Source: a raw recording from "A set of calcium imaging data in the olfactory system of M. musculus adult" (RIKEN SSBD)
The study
In vivo two-photon GCaMP imaging of sensory neuron cell bodies, their axon terminals in olfactory bulb glomeruli, and mitral/tufted cells. The collection compares activity during nasal airflow (natural breathing, artificial sniffing or continuous flow) and during odors at several dilutions.

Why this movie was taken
It is one trial of many in a series on mechanosensory (airflow) responses, not chosen for what it shows. The site, olfactory epithelium with sensory neuron cell bodies, and an unnamed odor are inferred from a folder name. GCaMP (variant not recorded) brightens when calcium rises. Artificial sniffing is inferred at one cycle per 0.6 s. Stimulus times are not recorded; odor onset near 49 s is inferred from sampled trials of the series. Both panels show the same 509 x 24 µm strip, 0.66 µm per pixel. Top: fluorescence in gray, lightly smoothed. Bottom: dF/F against the mean of 42-47 s, blurred by 3 µm: black no change, red +18%, yellow +48%, white +90% or more, blue -15%, cyan -30%. The 282 frames, 0.106 s apart, each average 3 scans and cover 30.0-59.8 s of a 60 s recording. There is no motion or bleaching correction; airflow may move the tissue.

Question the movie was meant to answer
Does fluorescence in the strip change during artificial sniffing and around the presumed odor period, and if so where, when and for how long?

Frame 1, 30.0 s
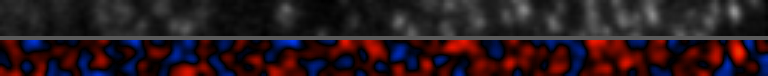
The strip probably crosses a field of olfactory sensory neuron cell bodies, with GCaMP reporting calcium in each. These bipolar neurons send a dendrite with cilia into the nasal mucus and an axon to the olfactory bulb. From other work, each mature neuron expresses essentially one odorant receptor. Receptor binding acts through Golf and adenylyl cyclase III to raise cAMP, opening cation channels; calcium-gated chloride efflux adds depolarization, and spiking brings more calcium into the soma. Some of these neurons also respond to air pressure, apparently through the same cAMP pathway, so artificial sniffing alone could drive a subset before odor arrives, presumably near 49 s.

At 30.0 s the neurons show no clear coordinated activation. GCaMP marks scattered soma-sized spots, denser and brighter toward one end of the strip, which may reflect expression, resting calcium or focal depth. Relative to the later 42-47 s baseline, small patches of modest increase and decrease intermingle, as expected from photon noise and slight tissue movement. Increases are somewhat commoner in the brighter half, and the close-up patch there reaches roughly 20-30%. That could be mildly higher calcium in a few cells, or slow bleaching before the baseline; one frame cannot separate these or reveal a sniff rhythm.

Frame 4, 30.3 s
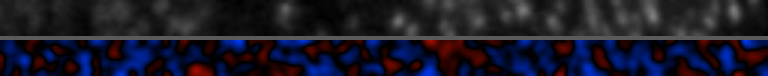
The sensory neurons show no sustained or cell-specific calcium response over these 0.3 s. Instead, fluorescence slips from slightly above the 42-47 s baseline, mainly in the densely labelled half, to slightly below it across most of the strip. The patches in between are mixed and reshuffle at each step, and the close-up patch loses its increase without tracking any one soma.

A small dip shared by bright and dim regions is probably not many neurons clearing calcium together, but its speed alone cannot decide this. Many somatic GCaMP signals last several hundred milliseconds, yet GCaMP6f has a reported decay of about 150 ms in cortical neurons [PMC7378796], and the variant here is unknown. A slight focal shift of the epithelium, driven by airflow or breathing, fits the shared change better: the somata keep their lateral positions but could have moved in depth. The interval is half of the inferred 0.6 s sniff cycle, so only repeated swings could link it to sniffing. The fall below baseline this quickly also weakens my earlier suggestion that raised calcium or slow bleaching explained the first frame.

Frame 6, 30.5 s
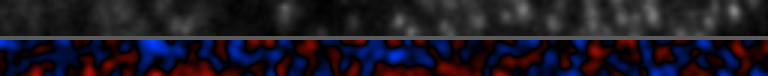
The sensory neurons still show no calcium response that stays with individual cells. The small field-wide dip deepens slightly at 30.4 s, then gives way by 30.5 s to a near-even mix of gains and losses around baseline. The same somata remain visible at about the same brightness, and none brightens progressively.

The partial recovery takes about 0.1 s and is shared by bright and dim regions, which favours a small shift of the epithelium over many neurons regaining calcium together. At 30.5 s gains are commoner along one long edge of the strip and losses along the other, as a slight sideways or tilting movement could produce, though noise remains possible. The strongest local loss, roughly 15-20%, lies in a dim area where few photons make dF/F unreliable, so it probably does not mark inhibited neurons. The swing since 30.0 s spans nearly one presumed sniff cycle, but a single swing cannot establish a rhythm.

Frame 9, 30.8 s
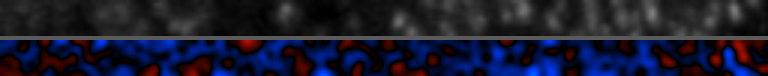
The epithelium is probably moving slightly with the airflow again. At 30.6 s fluorescence rises above the 42-47 s baseline across most of the strip, then partly subsides by 30.7 s and falls below baseline almost everywhere by 30.8 s. Several of the strongest gains, roughly 20-25%, coincide with visible somata in the densely labelled half, more clearly than before.

That match could mean brief calcium entry into airflow-sensitive neurons. Reversal within about 0.2 s would be fast for many GCaMP variants but not impossible for the quickest ones, so the stronger argument is that somata and dim regions swing together, whereas airflow sensitivity should differ from neuron to neuron. A small depth shift that brings somata into focus and out again explains both features better, though it could hide a small calcium component. The highs at 30.0 and 30.6 s are one presumed sniff cycle apart, which strengthens the link to sniffing, although two peaks remain weak evidence for a rhythm. No neuron holds its increase, so no lasting response has appeared.

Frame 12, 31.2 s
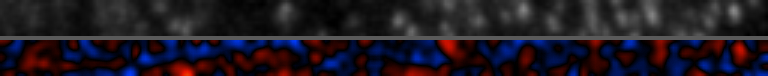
The epithelium is probably still shifting slightly with airflow, with no spreading neuronal activation. Fluorescence stays mostly below the 42-47 s baseline through 31.1 s, then returns to a near-even mix of gains and losses at 31.2 s. This rise comes about 0.6 s after the 30.6 s high, as the presumed sniff rhythm predicts, but it is weaker, so the rhythm remains tentative. Its spread across bright and dim regions still favours movement over calcium entry into many neurons together.

One small cluster of somata along an edge of the sparser half behaves differently: a patch there stays above baseline throughout and is strongest, roughly 20-30%, at 31.2 s. Those neurons might hold slightly higher calcium than during the baseline, or the cluster may simply sit a little displaced from its baseline position. A soma near the densely labelled end also gains at 31.1 and 31.2 s, but two frames are too few to call a response.

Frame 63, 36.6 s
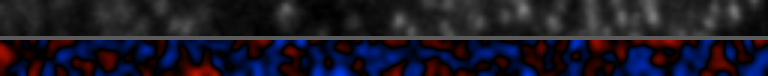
The sensory neurons are in much the same state as five seconds earlier, with no calcium build-up or loss outlasting a cycle. The same somata keep their positions and relative brightness, and fluorescence still swings around the 42-47 s baseline, which argues against appreciable bleaching or slow adaptation here.

The swing itself is now well supported: it has repeated every 0.60 s or so since 31.2 s, matching the presumed sniff cycle. Most of the strip is above baseline at 35.4-35.5 s, falls several percent below it by 35.8 s, recovers by 36.0-36.2 s and dips again at 36.4-36.5 s. Each fall takes only 0.2-0.3 s, and bright somata and dim regions rise and fall together. In other work airflow responses are specific to glomeruli, and so presumably to receptors [PMC12506969], so a swing shared by nearly everything remains likelier to be airflow-driven movement of the epithelium than calcium cycling in many neurons, though it could mask a small sniff-locked signal.

The edge cluster of somata in the sparser half also loses its gain at 36.4 s and partly regains it at 36.5-36.6 s, which weakens my suggestion of steadily raised calcium there.

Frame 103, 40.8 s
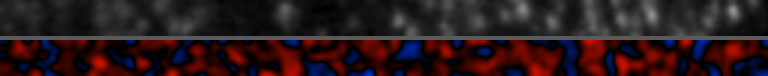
The sensory neurons remain in the state seen four seconds earlier, with no calcium build-up or loss that outlasts the rapid swing. The same somata keep their positions and relative brightness, and gains are small even when they cover most of the strip, as now.

Fluorescence is below the 42-47 s baseline at 40.0-40.1 s, above it by 40.2 s, below again at 40.5 s and above at 40.8 s. These highs are 0.6 s apart and continue the regular series of swings seen since 30.0 s, each a few percent either way, so the swing is locked to the presumed sniff cycle.

The rise takes 0.1-0.2 s and the fall 0.2-0.3 s, in bright and dim regions alike and at nearly the same phase in different somata, so airflow probably still moves the epithelium. Small sniff-locked calcium signals could be hidden. The edge cluster in the sparser half no longer holds a gain, so I drop the idea of steadily raised calcium there.

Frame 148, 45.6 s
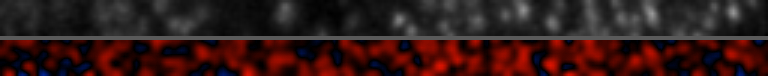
The sensory neurons are in the same state as five seconds earlier, with no lasting calcium change before the presumed odor. The same somata keep their positions and relative brightness. These frames lie inside the 42-47 s baseline window, so dF/F must average near zero here, and the unchanged raw fluorescence is the better evidence for stability.

The sniff-like swing persists: fluorescence is high at 44.4, 45.1 and 45.6 s and low at 44.7-44.8 and 45.3-45.5 s, again about 0.6 s apart. The latest rise, from mostly below to mostly above baseline, takes about 0.1 s and includes dim regions, so airflow-driven movement of the epithelium still explains it best.

The swing is often clearer in the densely labelled half. Somata moving through focus could produce that, but so could a small sniff-locked calcium signal in airflow-sensitive neurons. Any odor response will need to outlast this cycle or stay with particular somata.

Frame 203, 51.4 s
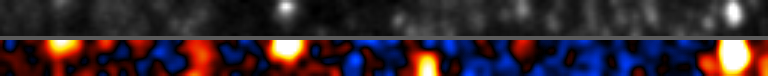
A small set of sensory neurons switches on together at about 48.5 s, the first response in this trial that stays with individual cells. Within 0.1-0.2 s the soma in the sparser half, the one near the densely labelled end, a neighbour of that soma and a cell at each edge all brighten. The sparser-half soma reaches +90% by about 49.0 s, the end soma by about 49.2 s and the first edge cell by 49.7 s; all three stay there from 50.3 to 51.4 s, through nearly two sniff cycles. The cell at the opposite edge climbs more slowly and first reaches +90% near 51.0 s. Several other sites gain less.

Sniffing was already under way without such a response, so the presumed odor is the likelier cause, arriving by 48.5 s. Probably these neurons carry receptors it activates, with cAMP-driven firing sustaining calcium entry. The shared onset and different climbs would fit receptors differing in affinity or cells differing in calcium handling.

The end soma's neighbour peaks near 49.4 s at roughly +60% and is already falling while the end soma still rises. Stray light from the end soma would have risen with it, so the neighbour probably responds and adapts on its own.

Most other somata show no comparable response and still swing, with highs at 50.4-50.5 and 51.0 s. The dip of the densely labelled half at 51.3-51.4 s is no deeper than earlier sniff troughs and gives no sign of inhibition.

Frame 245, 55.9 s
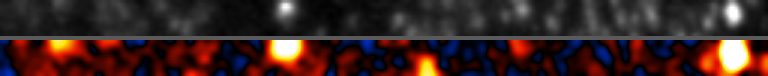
The responding sensory neurons still hold raised calcium at 55.9 s, but nearly all of them have started to subside. The soma in the sparser half and the one near the densely labelled end stay at or beyond +90% through every phase of the sniff swing. The dF/F display clips there, but raw fluorescence around both somata has fallen by about a tenth from its highest level near 52 s. The two edge cells have dropped to roughly +55-60%, and the weaker sites, including the end soma's neighbour and a diffuse site in the sparser half, have faded too.

A decline over several seconds could mean the odor has ended and calcium is being cleared, or that the neurons are adapting to continuing odor. In other work, calcium-calmodulin desensitizes the cAMP-gated channels [PMC7198493]. Without the odor's end time, these cannot be separated.

Most other somata swing around baseline, with highs near 55.2 and 55.9 s. One patch of the densely labelled half, beside the edge cell there, now barely returns to baseline even at the sniff peaks, while the somata farther toward the end do. A local change in focus or a modest drop in calcium could explain it.

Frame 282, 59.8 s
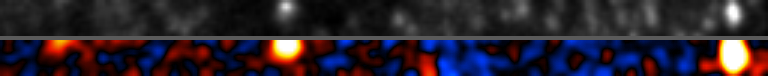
The odor-period response is waning in every responding neuron, at different rates, but has not ended when the movie does. The soma in the sparser half and the one near the densely labelled end remain at or beyond +90% through every sniff phase, so their calcium has stayed high for more than 10 s. Both are nevertheless declining: raw fluorescence around each is about a fifth below its highest level. The end soma's centre seems to hold steady only because it saturates the display. The two edge cells have fallen further, to roughly +30% and +45%. Weaker receptor drive could let these cells clear calcium sooner, but odor offset and adaptation remain inseparable.

Most other somata still swing around their pre-odor level, with lows at 58.6, 59.3 and 59.7-59.8 s, which argues against general bleaching. The patch of the densely labelled half beside the edge cell averages several percent below baseline and its sniff peaks stay slightly under it. Slow focal drift probably explains this shallow, diffuse loss; odor-evoked suppression is possible but not established.

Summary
Olfactory sensory neurons, each mostly expressing one odorant receptor, convert receptor binding into cAMP, depolarization and spiking, and GCaMP reports the calcium that enters the soma. From 30.0 to about 48.4 s no neuron held a lasting calcium rise. Fluorescence swung a few percent around baseline every 0.60 s, in phase across bright and dim regions, probably because artificial sniffing moved the epithelium.

At about 48.5 s a small set of neurons brightened together: a soma in the sparser half, one near the densely labelled end, its neighbour, a cell at each edge and a few weaker sites. The two strongest passed +90% by 49.0 and 49.2 s. Presumably their receptors bind the odor; a second trial shows the same sites rising at the same time. The two strongest stayed clipped to 59.8 s while raw fluorescence around them fell by about a fifth, and the edge cells fell to roughly +30-45%. Most other somata kept swinging around baseline.

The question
Largely answered. During sniffing alone (30.0-48.4 s), fluorescence swings by a few percent across the whole strip at the sniff period, as at 30.6 and 30.8 s, but no sustained cellular response appears. Tissue movement could hide small airflow-evoked calcium signals.

Around the presumed odor the answer is clear in place and onset: five clear sites and several weaker ones rise from about 48.5 s. The strongest responses last at least 11 s and outlast the movie, although all are declining by its end. Odor as the cause is inferred, since stimulus times are missing; the onset slightly precedes the estimated 49 s.

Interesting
1. The responding neurons start together but peak at different times. The end soma's neighbour peaks near 49.4 s and then falls while the end soma and an edge cell climb until about 51-52 s. Receptor affinity, adaptation or calcium handling may differ. The order is fairly secure, since a second trial repeats it, but the cause is not. A concentration series with recorded odor onset would test it. The end soma's apparent steps at sniff intervals add nothing clear beyond a steady rise with the ordinary swing on top.

2. The responses also fade at different rates: one edge cell loses most of its rise by 59.8 s, the two strongest somata about a quarter. The odor may have ended or the neurons may be adapting. The difference is secure and recurs in the second trial; the cause is open. Known odor offset and unclipped, motion-corrected recordings would separate these.

3. Somata swing at the sniff rhythm by different amounts, roughly 3-12%, but at nearly the same phase. Movement into and out of focus explains the shared phase, and sideways shifts of roughly 0.1 µm or less accompany it. Some of the difference could still be airflow-evoked calcium. Confidence in movement is moderate. A calcium-insensitive reference fluorophore, or the same cells under continuous flow, would test it.

